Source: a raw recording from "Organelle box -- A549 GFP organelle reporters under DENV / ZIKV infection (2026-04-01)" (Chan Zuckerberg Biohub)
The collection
Live A549 human lung adenocarcinoma cells, each well carrying one GFP-tagged organelle marker, were imaged in 3D on a spinning-disk confocal without virus or with Dengue or Zika virus, two wells per condition, so that organelles and cell shape can be compared over time. With this marker there are 17 uninfected, 18 Dengue and 17 Zika fields.

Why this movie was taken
It is one uninfected control field (well D1), not chosen for what it shows. Left: GFP-tagged CLTA, a marker for clathrin-coated vesicles, as the archive's maximum projection, which may not span the whole cell depth; it is reduced in size, at gamma 0.7 and fixed contrast, and the brightest parts can saturate. Right: label-free phase of the same field, one plane, reconstructed from brightfield. There is no nuclear, membrane or infection channel. Four frames at 0, 6, 12 and 18 h after the first frame; 0.352 µm per pixel. In the infected wells, filming began a few hours after virus was added. Cells can move, divide or detach unseen between frames. Bleaching, drift and focus are uncorrected.

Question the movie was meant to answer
Without virus, what do the CLTA signal, the cells and the cell layer look like over 18 h, and what, if anything, changes, as a baseline for the infected wells?

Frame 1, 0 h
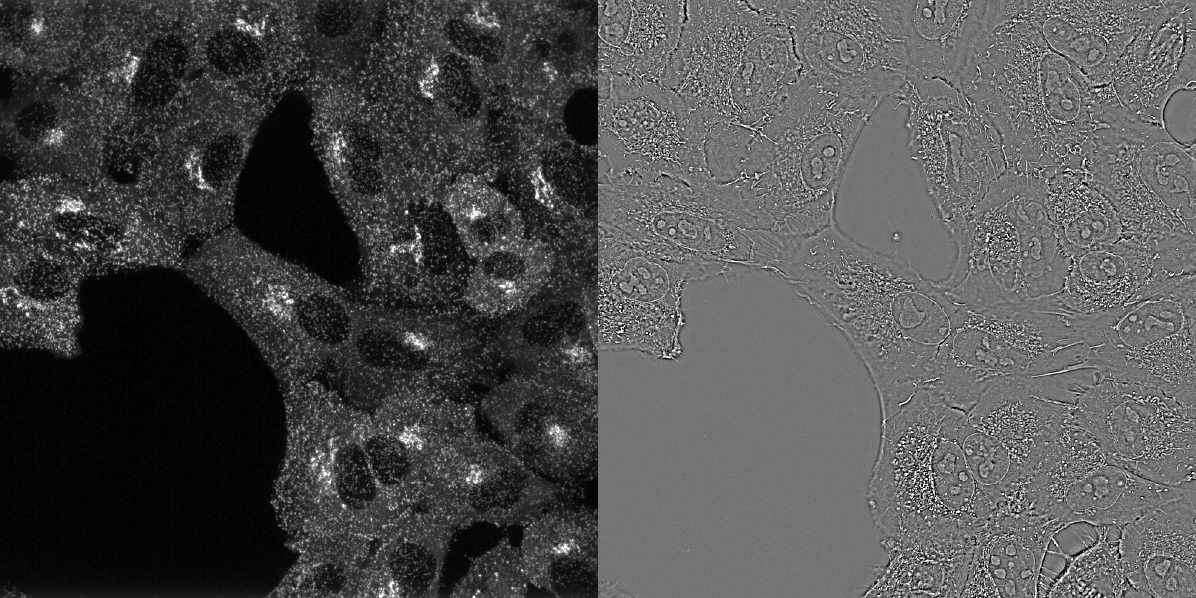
These A549 lung epithelial cells run a steady clathrin economy: triskelia of heavy and light chains, including the tagged CLTA, assemble into coats that bud cargo from the plasma membrane and from the trans-Golgi network and endosomes, then disassemble into a cytosolic pool. Both sites appear active here. Fine CLTA puncta pepper every cell, probably coated pits and vesicles plus some endosomal coats, while a dense cluster or ribbon beside most nuclei fits clathrin at the trans-Golgi and nearby recycling endosomes. The haze between puncta probably includes unassembled CLTA. Nuclei exclude the marker, and the dots projected over them likely lie on membrane above or below.

The layer is healthy but not confluent. Phase shows mostly flat, spread cells with intact nuclei, clear nucleoli and granular cytoplasm, around one large gap, a smaller one and two minor openings near the field edge. Smooth, concave margins, where a stretched cell bridges the two main gaps, suggest edges under contractile tension. One minor opening is crossed by taut strands running from a cell cut by the field edge. That cell has no nuclear void; even CLTA haze fills its centre, where phase shows coarse bars. It is probably rounding for mitosis and leaving retraction fibres behind. Two small, brighter adjoining cells, each with its own juxtanuclear cluster, may be recent daughters, although a thicker shape would also brighten a projection.

Dengue and Zika use clathrin-mediated endocytosis in several human cell types, but not always: in A549, blocking clathrin uptake raised Dengue-3 yield [PMC4607419]. This uninfected field tests how much CLTA distribution and layer shape change through ordinary growth, migration and imaging alone.

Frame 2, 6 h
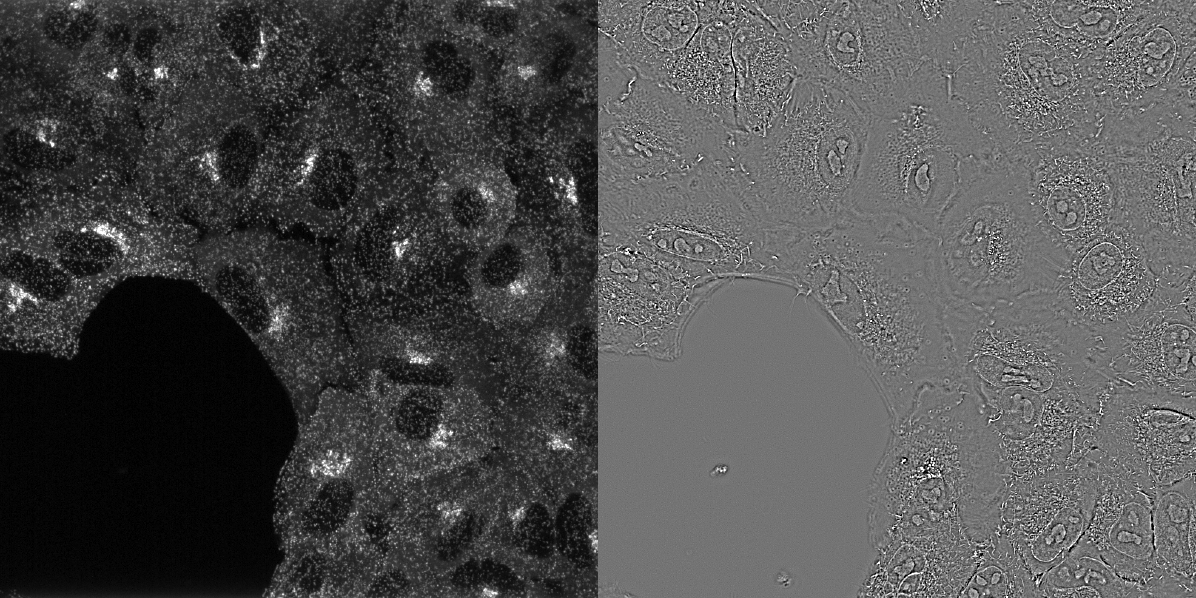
The epithelial layer has sealed its smaller gap, and the strand-crossed slit near the field edge, while leaving the large gap open. Neighbouring cells now cover the former spaces with thin, CLTA-punctate cytoplasm, leaving only narrow dark seams where their edges meet or nearly meet. Closure probably combined lamellipodial crawling with cell spreading, but six-hour sampling misses the mechanism. The large gap keeps its smooth, concave margin, with only slight local filling (about 2% of its area in view).

Proliferation probably contributes. Where one large nucleus lay near the top of the layer, two smaller nuclei now sit on either side of a straight cell border, each cell with a compact CLTA cluster, as expected of recent daughters with reassembled Golgi. Two abutting nuclei near the sealed slit could likewise descend from the probable mitotic cell there, though a neighbour could have moved in.

Cells rearranged too. The pair of small, bright cells has flattened and dimmed, which fits post-mitotic respreading and thinner cytoplasm, although bleaching may contribute. In what is probably the same bridging cell, the juxtanuclear CLTA cluster now lies on the opposite side of the nucleus, suggesting that nucleus and Golgi repositioned as the cell moved. Below it, one nucleus looks narrower against a neighbour's, perhaps squeezed by crowding.

Puncta and compact juxtanuclear clusters persist throughout, so clathrin organisation appears maintained despite this remodelling.

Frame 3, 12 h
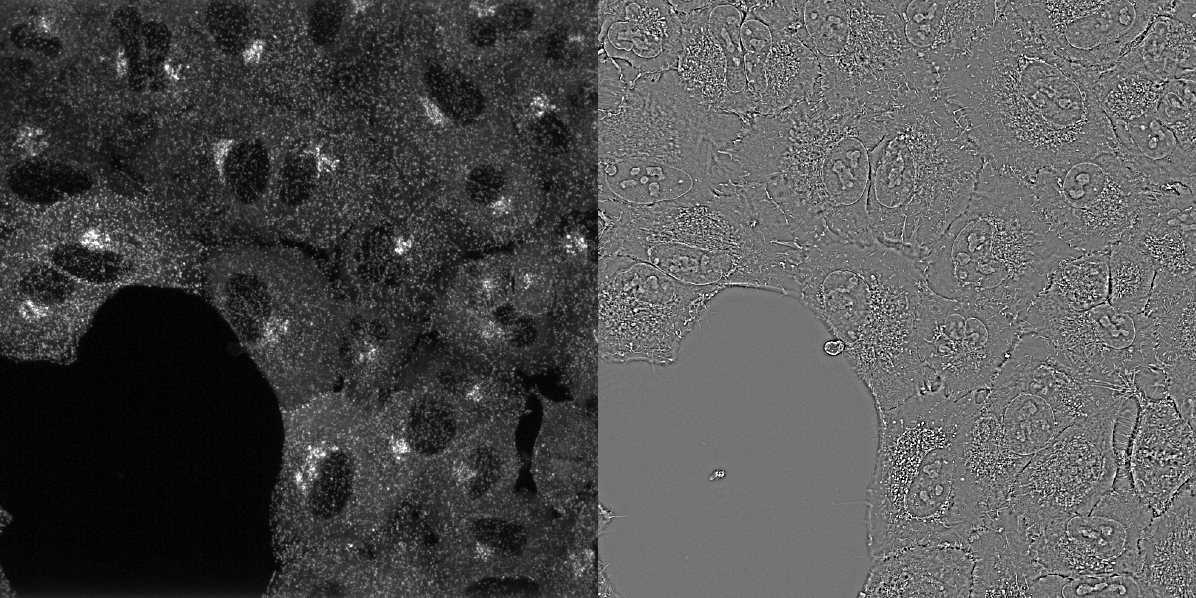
The layer is still remodelling, and a cell entering division probably opens its newest slit. The slit, away from the large gap, is crossed by fine strands in phase and borders a cell with no CLTA nuclear void or compact juxtanuclear cluster, and coarse granules or bars in its centre. That fits a mitotic cell drawing in its margin and leaving retraction fibres, as known in other cells when focal adhesions shrink at mitotic entry [PMC9106588]; without a DNA marker, simple retraction under tension remains possible. The large gap narrows only slightly along its right and upper margins, and a small piece of cell has entered at its far side, while its smooth concave edge persists.

Above the gap, two nuclei that were well separated now lie close across a shared border, with CLTA clusters on their outer sides. Because two nuclei were already there, neighbours moving together and repolarising explain this better than division. Near the two formerly bright cells, small cells now abut along a straight cleft and there are more separate clusters, suggesting division or cells moving in; six-hour gaps leave lineage unresolved.

Puncta persist everywhere, but they and many juxtanuclear clusters stand out less from the haze, while the typical cell signal has not fallen. Golgi-endosomal rearrangement, thicker crowded cells, focus or bleaching could all contribute. Without virus, shifting clusters and short-lived gaps are therefore part of the baseline.

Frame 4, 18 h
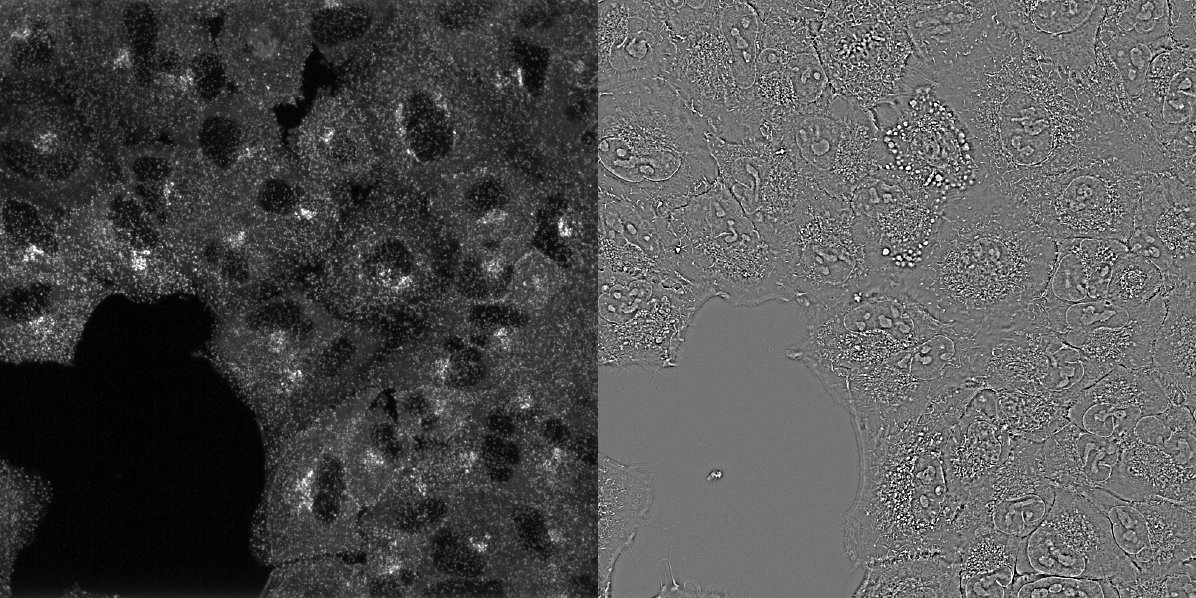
Division now visibly shapes the layer. Beside a newly opened gap, higher up, a cell has lost its nuclear void and compact CLTA cluster; instead a smooth CLTA patch fills its centre, about three times brighter than interphase nuclei, over coarse bars in phase that resemble condensed chromosomes. CLTA is known to concentrate on the mitotic spindle, where clathrin stabilises kinetochore fibres [PMC2994903], so this is probably a mitotic cell, and its rounding probably opened the strand-crossed gap. The slit seen at 12 h has sealed, with small paired nuclei near where its probable mitotic neighbour lay.

Along the large gap, the right margin has advanced by roughly 3–7 µm, a cell has spread in from the far side, and the smooth arch is now notched and irregular. The gap's area in view fell about 15%, suggesting a shift from tension-held edge toward local protrusion.

Across the new gap, rounded, refractile globules fringe one cell and the outer edge of the cell just below. They could be surface blebs, perhaps during retraction or post-mitotic respreading, or vacuoles or lipid droplets; CLTA does not settle which, and puncta, clusters and nuclei remain there.

More closely packed, often smaller nuclei, about 40 in view against about 27 at the start, fit division and inward movement. In what is probably the same central cell, a compact CLTA cluster has loosened and moved roughly a quarter-turn around the nucleus. Puncta persist throughout, so the uninfected baseline preserves interphase clathrin organisation but includes mitotic reorganisation, cluster loosening, transient gaps and occasional globule-bearing cells.

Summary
Clathrin coats assemble on the plasma membrane, trans-Golgi and endosomes, bud cargo and disassemble into a cytosolic pool. CLTA fits this cycle as scattered puncta, diffuse haze and juxtanuclear clusters, although six-hour sampling cannot show vesicle turnover.

At 0 h, flat, spread A549 cells surrounded a large gap, a smaller one and minor openings, and a stretched cell bridged the two main gaps. By 6 h, cells had covered the smaller gap and a strand-crossed slit, a large nucleus had been replaced by a probable daughter pair, and a bright, compact pair had flattened and dimmed. By 12 h, a slit had opened elsewhere, crossed by fine strands, beside a probable mitotic cell. By 18 h it had sealed, and another gap had opened beside a cell with a spindle-like CLTA patch and no nuclear void; refractile globules fringed two cells across it. The large gap persisted, 22% smaller in view, but its right margin advanced, its smooth arch became notched, and a cell spread in from the far side.

Nuclei in view rose from about 27 to about 40, consistent with proliferation plus inward movement. Puncta persisted, while many clusters dimmed, loosened or changed position around the nucleus.

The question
The movie answers this largely for one field. All four frames show widespread CLTA puncta and mostly intact, spread cells, so the basic organisation persists without virus. The layer grows denser, closes gaps and advances slowly into the large one, while short-lived slits open beside probable mitotic cells. Mitosis itself removes the nuclear void and compact cluster. Such changes alone therefore should not be assigned to infection.

Typical cell signal did not fall, but punctate contrast dropped about 21% over 18 h here and 16–27% across the four uninfected fields examined. This common trend may combine bleaching, crowding, focus and real redistribution, and infected wells should be compared against it. Globule-fringed cells and mitotic cells with neighbouring gaps also appear in other uninfected fields. Endocytic rate, division rate and death cannot be measured here, and four fields do not define the full normal range.

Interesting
1. In a large upper-right cell, CLTA goes from a mainly one-sided cluster at 12 h to patches around both sides of the nucleus at 18 h. This could reflect Golgi unlinking in G2, which other cells need for mitotic entry [PMC10941482], or endosomal redistribution. Moderate confidence in the pattern, low in the cause; test with trans-Golgi, endosome and cell-cycle markers.

2. The cell at the large gap's right margin has its CLTA cluster on the gap-facing side at 12 and 18 h, and its edge advances between them. Golgi orientation may support protrusion, as in other migrating cells. However, what may be the same cell already had this orientation at 0 h, when the edge was nearly static, and the bridging cell does not keep it, so confidence is low; test with frequent imaging, a Golgi marker and Cdc42 inhibition.

3. Strand-crossed openings at 0, 12 and 18 h each border a cell without a CLTA nuclear void. Mitotic rounding probably opens these gaps and respreading daughters close them, so CLTA may mark mitosis here without a DNA channel. Confidence is fairly high for mitosis at 18 h, moderate at 12 h, and lower at 0 h, where the field edge cuts the cell. The nearby globules may be blebs of respreading cells, but stress remains possible. Test with minute-scale imaging and DNA, tubulin, membrane, lipid and caspase reporters.

